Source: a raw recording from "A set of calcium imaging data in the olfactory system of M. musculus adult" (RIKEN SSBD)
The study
In vivo two-photon GCaMP imaging of the adult mouse olfactory system (sensory neurons, their axon terminals in glomeruli, mitral/tufted cells), made to compare activity under different nasal airflows and during odors at several dilutions.

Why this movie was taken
It is one of many recordings, in a series on amyl acetate/valeraldehyde mixtures under periodic or continuous airflow. It films mitral/tufted cells in the olfactory bulb (dendrites in glomeruli, inferred); GCaMP variant not recorded. Odor: mixture 'VALaa' 1:100000 (inferred from the label; proportions unknown). Airflow: periodic, one artificial sniff per 0.6 s (inferred). Stimulus times are not recorded; first of six odor presentations at about 48 s, inferred from sampled trials of the series. Both panels show the same 509 x 24 µm strip, 0.66 µm per pixel. Top, gray: fluorescence. Bottom: dF/F against the mean of 41-46 s (black no change; red +30%, yellow +80%, white +150% or more; blue -25%, cyan -50%), 4 µm blur, detector offset not subtracted. 188 frames, 0.106 s apart, each the mean of 3 scans, covering 41.0-60.8 s of 315 s. No motion or bleaching correction, so movement or focus shifts can mimic signal changes.

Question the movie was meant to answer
Does fluorescence in the strip change with sniffs or around the inferred odor onset, and if so where, when and in which direction?

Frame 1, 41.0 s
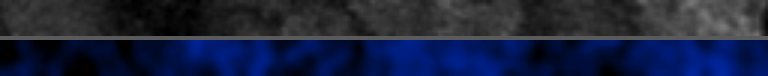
The strip most likely crosses several glomeruli of the olfactory bulb, where mitral and tufted cells spread their apical dendritic tufts. In mice, each glomerulus collects axons from sensory neurons expressing one odorant receptor. Their glutamate depolarizes the tufts, calcium enters, and GCaMP brightens, while periglomerular and other local interneurons restrain both the axon terminals and the tufts. Sensory neurons also respond to airflow itself, so each artificial sniff, about every 0.6 s, could drive a small calcium rise even in clean air. The experiment asks whether a dilute amyl acetate/valeraldehyde mixture, expected near 48 s, adds to or suppresses that rhythm, and in which glomeruli.

At 41.0 s, before the inferred odor, the tissue is at rest. GCaMP fills broad, mottled patches tens of micrometres wide, consistent with dendritic neuropil, separated by dimmer zones that may be the spaces between glomeruli. Calcium signal in most patches sits modestly below its own 41–46 s mean, while the dim zones lie closer to it. Because that mean includes any sniff-driven peaks, these tufts are probably in a trough between sniffs; a slight focus shift could look the same, and one frame cannot establish a rhythm.

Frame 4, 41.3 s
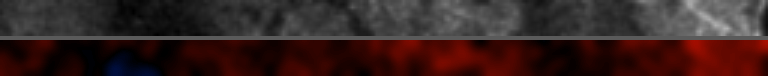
Most of the tufts have swung from below their mean to above it within 0.3 s, as expected if an artificial sniff of clean air drove sensory axons to release glutamate and calcium entered the mitral/tufted dendrites. This supports the earlier reading of a trough, and it comes well before the inferred odor.

The patches do not rise together. The mid-strip neuropil is already near its mean at 41.1 s and above it at 41.2 s, while the brightest patch, at the end of the strip, stays low at 41.1 s and passes its mean only by 41.3 s. A lag of about one frame could reflect different input latencies or local inhibition between glomeruli. The darkest zone barely joins in, consistent with little responsive dendrite there.

In the late patch a thin, straight process, probably a dendrite, becomes distinct as the signal rises. Calcium could brighten it, but so could a focus shift bringing it into plane. Only repeats every 0.6 s would tie this rise to sniffing.

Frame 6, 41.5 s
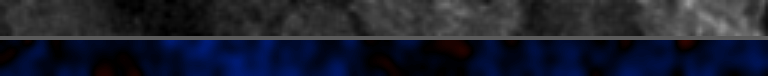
Calcium signal in the tufts has fallen back, ending the above-mean swing about 0.2 s after it spread along the strip. If a sniff drove it, sensory input has probably eased, aided by presynaptic and local inhibition, while pumps and exchangers clear calcium and GCaMP releases it.

The fall keeps the order of the rise. At 41.4 s the neuropil in the first third of the strip is already at or below its mean and the mid-strip patch is fading, yet the last patch is still high. That patch then drops below its mean within one frame, leaving only small spots above it by 41.5 s. Late on and late off favours a real difference in timing between glomeruli over noise.

Such a fast drop is possible for a fast GCaMP but would be surprising for a slow one, and the dim zone between the mid-strip and last patches dips too, so a focus shift may contribute. The thin process stays in place, only dimmer, which argues against a large shift.

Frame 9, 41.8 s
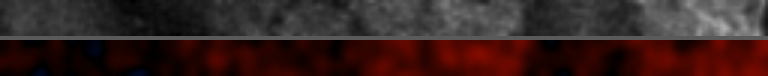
The tufts have passed through another trough and started a second rise about 0.6 s after the first, matching the artificial sniff interval. This is the first support for a sniff-locked rhythm in clean air, in which each sniff would renew sensory glutamate release and dendritic calcium entry.

The order repeats too: most neuropil is low at 41.6 s, with the last patch lowest; the mid-strip patch crosses its mean at 41.7 s, and the last patch follows by 41.8 s. These two now rise most, to about 10% above their means, the neuropil before mid-strip rises about half as much and the first patch gains little, suggesting that glomeruli differ in both strength and timing of airflow drive.

Movement is not excluded, since breathing could be similarly periodic. The thin process nearly fades at 41.6 s and is distinct again at 41.7 s, while its surrounding patch is still below its mean; a small focus shift could do this, or the process may simply gain calcium sooner. Two cycles remain thin evidence.

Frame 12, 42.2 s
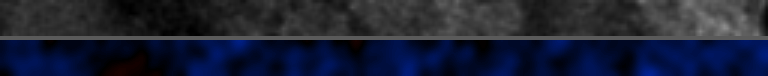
The second calcium rise has peaked and collapsed, leaving nearly all the tufts below their mean about 0.6 s after the last trough. A second full cycle at the sniff interval strengthens the case for airflow-driven input in clean air: sensory drive probably wanes, inhibition holds the tufts down, and calcium is cleared.

The mid-strip and last patches stay about 10% above their means at 42.0 s, when the first patch has already slipped back to its mean; the neuropil just before mid-strip is still high with them. By 42.1 s the mid-strip and last patches fade almost together, so the last patch's late shut-off is not clearly repeated.

Movement looks too small to produce the cycle. A rounded glomerulus-like border just before mid-strip is clearer at 42.0–42.1 s than in the trough, but its contrast changes in proportion to the brightness around it, as a calcium rise alone would do, and the tissue shifts sideways by no more than about 0.2 µm. The dim zone before the last patch falls in step with the tufts, as weak airflow-driven neuropil would. A slight focus shift cannot be excluded.

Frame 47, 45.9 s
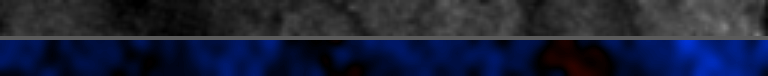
The tufts are still cycling about their mean in clean air, with no lasting rise or fall since 42.2 s, so this is a baseline against which to judge the odor. Troughs at 44.6, 45.2 and 45.9 s, separated by broad rises, fit one calcium cycle per 0.6 s sniff. In companion recordings of the same strip under continuous airflow this rhythm is absent, which ties it to the airflow pulses.

Cycle size varies in the last patch, which peaks about 9% above its mean at 44.9 s but 13% at 45.6 s, when it outlasts the mid-strip neuropil. Its late shut-off therefore recurs only in some cycles, perhaps because sensory drive or local inhibition varies from sniff to sniff.

Part of the dim zone before the last patch is already back at or above its mean at 44.7 and 45.9 s, when its neighbours are still low. It falls with them and then recovers first, so it probably contains early-responding neuropil rather than cells in opposite phase. The thin process brightens on each rise and fades in the deepest troughs, as calcium alone could make it do, though a small focus shift remains possible.

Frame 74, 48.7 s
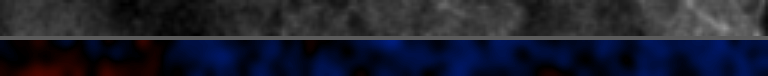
The tufts keep following the 0.6 s rhythm past the inferred odor onset, with no clear odor response by 48.7 s. The calcium signal is in a trough at 47.6–47.7 s, rises along the strip by 47.9 s, falls everywhere by 48.2 s and rises again by 48.4 s. The last patch peaks about 17% above its mean at 48.0 s and 15% at 48.5 s, only slightly above its earlier clean-air cycles, so this is not recruitment by odor. It again rises late at 48.3–48.4 s and outlasts the mid-strip tufts in both cycles.

One candidate change is at the start of the strip, where the first patch rises at 48.4 s to about 12% above its mean at 48.5 s, its largest peak so far, and stays partly above its mean at 48.7 s, when most neighbours are low. Odor-driven axons could be prolonging its excitation, but one cycle cannot exclude slower decay or ordinary variability.

The dim zone before the last patch again leads: it is about at its mean at 47.7 s and above it by 48.3 s, before the last patch, then joins the general rise.

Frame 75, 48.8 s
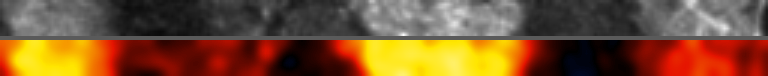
The mixture has probably reached the nose: two glomeruli switch on together, far more strongly than in any earlier cycle. Within one frame, GCaMP in the first patch and the mid-strip patch jumps from about its baseline mean or below to roughly 80% above it. Such speed suggests near-synchronous glutamate release from many odor-activated sensory axons, depolarizing the tufts and opening calcium channels. It falls at or just before the next expected sniff rise, so the first odor-laden sniff is a likely trigger.

The response is selective. Both patches end at sharp borders, as expected for separate glomeruli with different receptor input; the mid-strip one is about 110 µm across, large for a mouse glomerulus (median effective diameter about 78 µm, PMC12686850). The last patch rises only about a third as much, the neuropil between them weakly, and the dim zone beyond mid-strip barely changes. The thin process stays put, so a focus shift alone is unlikely.

The first patch's lingering signal at 48.7 s was weak and spread past its present border, so it was not clearly a forerunner.

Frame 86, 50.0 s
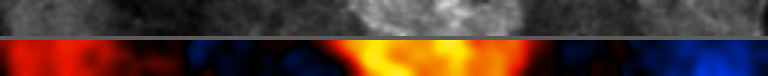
The odor drives two calcium pulses, one sniff interval apart, and the glomeruli ride them on different footings. Calcium in all the tufts peaks near 49.0 s and again near 49.6 s. Between these peaks the first patch falls from about 105% to about 50% above its mean, then regains about 100% by 49.6 s. The mid-strip patch reaches the 150% display limit at both peaks and dips to about 130% at 49.4 s, so it follows the same pulses from a higher floor. Its sensory input is probably stronger or longer-lasting, so calcium enters faster than pumps can clear it.

The spacing suits sniff-driven release, but companion recordings of this strip under continuous airflow also show two odor peaks about 0.6 s apart. The odor itself is therefore probably delivered in pulses, and airflow need not cause the second peak.

That second peak is no larger, and in the last patch it is weaker (about 35–40%, after 65%), so the response is not building up; receptor adaptation or inhibition could limit it. By 50.0 s the last patch is about 10% below its mean, a typical clean-air trough, while the mid-strip patch is still about 65% above. The glomerular borders hold their positions, so movement cannot explain the large selective rise.

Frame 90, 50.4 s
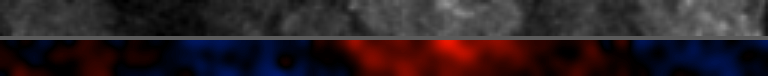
The odor response is ending: the two odor-activated glomeruli lose calcium at every step, even through about 50.2 s, when the 0.6 s rhythm predicts another peak. The mid-strip patch falls from about 65% above its mean to roughly 13%, halving about every 0.2 s, with a small bright core lasting longest, while the first patch returns from about 25% to near its mean. Sensory glutamate release has probably dropped too low to renew calcium entry, so pumps clear the remainder. Odor ending, receptor adaptation or inhibition could each explain this; the stimulus duration is unknown.

A sniff still seems to arrive. The weaker neuropil before mid-strip edges up at 50.2–50.3 s and falls below its mean by 50.4 s, and the dim zone beyond mid-strip rises modestly. The last patch climbs from about 13% below its mean to slightly below it, without crossing, so it misses the peak of about 10% or more seen in most clean-air cycles. That leaves room for lingering lateral inhibition, but a weakened airflow drive would look similar. The glomerular borders stay put, so focus shift is unlikely to cause the selective decay.

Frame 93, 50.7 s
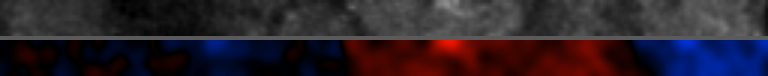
The odor response has dwindled to a small residue, and the sniff rhythm shows through again. Calcium in the last patch falls from just under its mean to about 18% below by 50.6 s, a little deeper than its clean-air troughs, then starts back at 50.7 s. With the trough near 50.1 s, this makes one sniff cycle, so airflow probably still drives sensory release there. The weaker neuropil before mid-strip dips and recovers in step, while the first patch wavers just above its mean.

The mid-strip glomerulus halves once more, from about 13% to 6% above its mean at 50.6 s, then turns up to about 10% at 50.7 s, its brightest core to 25–30%. Slow calcium clearance could leave a residue, but the upturn suggests a little renewed input. The dim zone beyond it again rises before the last patch.

Lateral inhibition may deepen the last patch's trough. Its fine bright structure also fades at 50.6 s, as lower calcium alone could make it do; a small focus shift is possible, although the mid-strip borders stay put.

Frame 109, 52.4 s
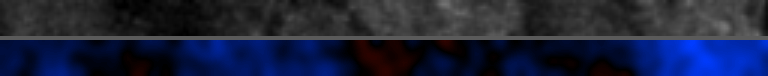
The tufts have largely returned to their airflow rhythm, but the odor has left opposite traces in two glomeruli. Calcium troughs at 51.3, 51.8 and 52.4 s flank broad peaks near 51.5 and 52.1 s, still one cycle per sniff. The mid-strip glomerulus peaks about 9–12% above its mean, close to its largest clean-air cycles, and falls to or slightly below its mean only in the troughs, so its average remains a few percent high. Pumps have probably cleared most of the odor-driven calcium, with slow clearance or slightly prolonged input behind the rest.

The last patch regains its mean at 51.0 s but peaks only about 4% above it in three successive cycles, where it usually reached about 10% or more before odor, and its troughs are slightly deeper, 15–19% below. The neuropil before mid-strip also runs a little low. Lateral inhibition from the active glomeruli or weakened airflow drive would both fit; in other work, mitral/tufted glomeruli show stronger suppression when odor excitation grows (PMC11908152).

The rounded border before mid-strip is again clearest at the peaks, when the tissue around it is brightest, so it does not require movement.

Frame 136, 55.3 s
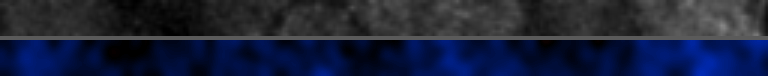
The tufts keep their clean-air rhythm while the last traces of the odor response fade. The mid-strip glomerulus still peaks about 13% above its mean at 53.3 and 53.8 s, slightly more than before odor, but averages near its mean from about 54 s. Calcium is low across the strip at 54.1–54.2 s, rises above its mean in most of the strip by 54.4 s, falls by 54.8 s, makes a weaker rise around 55.0–55.2 s and is low again at 55.3 s, still about one cycle per sniff.

The last patch's peaks grow from about 6–7% at 52.8–53.4 s to 10% at 53.9 s and 14% at 54.6 s, a size typical of clean air, so any inhibition or weakened airflow drive has eased. In the next cycle it only regains its mean, so recovery is uneven. The first patch is already low at 55.2 s, up to its border, while its neighbours stay near their means, so glomeruli still differ in when their input ends.

The dim zone beyond mid-strip again leads the last patch, exceeding its mean by 54.9 s. The thin process stays visible at 54.1 s as the patch around it falls, then fades by 54.2 s, so it may simply lose calcium slightly later.

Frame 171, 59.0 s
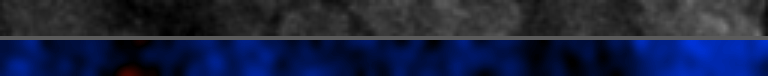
The tufts are still running on the airflow rhythm about 9 s after the odor response ended, with no renewed odor activity since 55.3 s. Calcium troughs near 57.8, 58.4 and 59.0 s are one sniff interval apart, so each sniff probably still renews sensory glutamate release.

The glomeruli keep their order from sniff to sniff. The mid-strip patch peaks about 6% above its mean at 58.1 s and 8% at 58.6 s, and the last patch follows about one frame later each time, at 7% and 9%. It also outlasts its neighbours at 58.3 s and falls about 15% below its mean in each trough. The first patch exceeded its mean at 56.3 and 57.5 s but only reaches about its mean at the last two peaks; residual adaptation, bleaching or ordinary variability could explain that.

In the darkest zone, a small spot exceeds its mean at 58.4 and 59.0 s, when the tufts are low. It does not keep a steady relation to the sniff cycle, so noise on a dim baseline or slight tissue shift is likelier there than opposite-phase cells.

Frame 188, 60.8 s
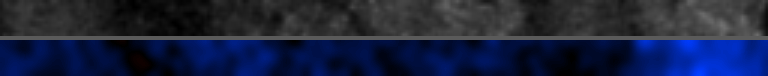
The tufts finish the recording window still locked to the airflow, with no renewed odor response in these cycles. Calcium troughs at 59.0, 59.6, 60.2 and 60.8 s, with whole-strip peaks near 60.0 and 60.5 s, fit one sensory volley per 0.6 s sniff. The mid-strip glomerulus peaks only about 12% and then 5% above its mean, far below its odor response, so these sniffs drive it much as they did before odor.

The order of recruitment also persists. Part of the dim zone beyond mid-strip is already above its mean at 59.6 s and the mid-strip tufts follow by 59.7 s, while the last patch is still partly low; at 60.4 s it lags again. Differences in input latency or local inhibition could explain this. The last patch fades with its neighbours at 60.1 s, so its late shut-off remains variable. The first patch barely exceeds its mean at 60.5 s and its peaks stay below the roughly 4–8% usual before odor, so it ends slightly low, perhaps from bleaching or weaker drive.

The spot in the darkest zone is above its mean at 59.6 s and again at 60.5–60.6 s, on both low and high phases of the tufts. That irregularity favours noise over an opposite-phase response.

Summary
Mitral and tufted cells receive glutamate from olfactory sensory axons in glomeruli, and GCaMP reports the resulting calcium entry into what are probably their dendritic tufts. In presumed clean air (41.0–48.7 s), calcium in most tufts rose and fell by about 5–15% every 0.6 s, the inferred sniff interval, probably because airflow itself drives sensory neurons. At 48.8 s the first and mid-strip glomeruli jumped to roughly 80% above their means within one frame, while the last patch rose about a third as much and the dim zone beyond mid-strip barely changed. Calcium peaked near 49.0 and 49.6 s, with the mid-strip glomerulus reaching 150%, the display limit, and dipping to about 130% between. The response then decayed, leaving a mid-strip residue of a few percent until about 54 s. The last patch ran low after the odor and regained a clear peak, about 14%, at 54.6 s. The rhythm continued to 60.8 s without another odor response.

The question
Yes, and the movie answers it clearly for the odor and well for the sniffs. Near the inferred onset, calcium rose strongly and selectively in the first and mid-strip glomeruli from 48.8 to about 50 s, and more weakly in the last patch, which then fell below its mean (about 10–20% at 50.0–50.6 s). Sharp, nearly stationary borders rule out movement as the main cause. The 0.6 s cycle is plain before and after the odor, and it is absent in two recordings of the same strip under continuous airflow, so it follows the airflow pulses. Sideways shifts stay within about 0.2 µm, and nearly the whole strip cycles in phase; a small focus shift from the pulses is not excluded. Odor timing is inferred, and this is one presentation.

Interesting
1. After its odor response, the last patch averaged about 7% below its mean from 50.4 to 52.2 s, with peaks of 4% or less, after 8–17% before odor. The same dip, about 4–10%, follows the odor in three companion recordings, including both with continuous airflow. Lateral inhibition from the active glomeruli or receptor adaptation could explain it. Confidence is high for the dip and low for the cause. Averaging all six presentations, imaging the sensory axons, then blocking GABA receptors locally would test it.

2. The odor response showed two peaks one sniff interval apart, the second no larger, and no third near 50.2 s. Two peaks about 0.6 s apart also appear under continuous airflow, so the odor was probably delivered as two pulses and the sniffs need not create them. Confidence is high in the pattern and moderate in the cause. Recording odor concentration with a photoionization detector would settle it.

3. The last patch followed the mid-strip tufts by about 0.05 s in 25 of 26 clean-air cycles, while the dim zone between them led by about 0.03 s. Glomeruli may differ in airflow latency or local inhibition. Confidence is moderate to high for the order and low for the cause. Faster imaging with a calcium-insensitive reference fluorophore, aligned to recorded airflow, would decide.

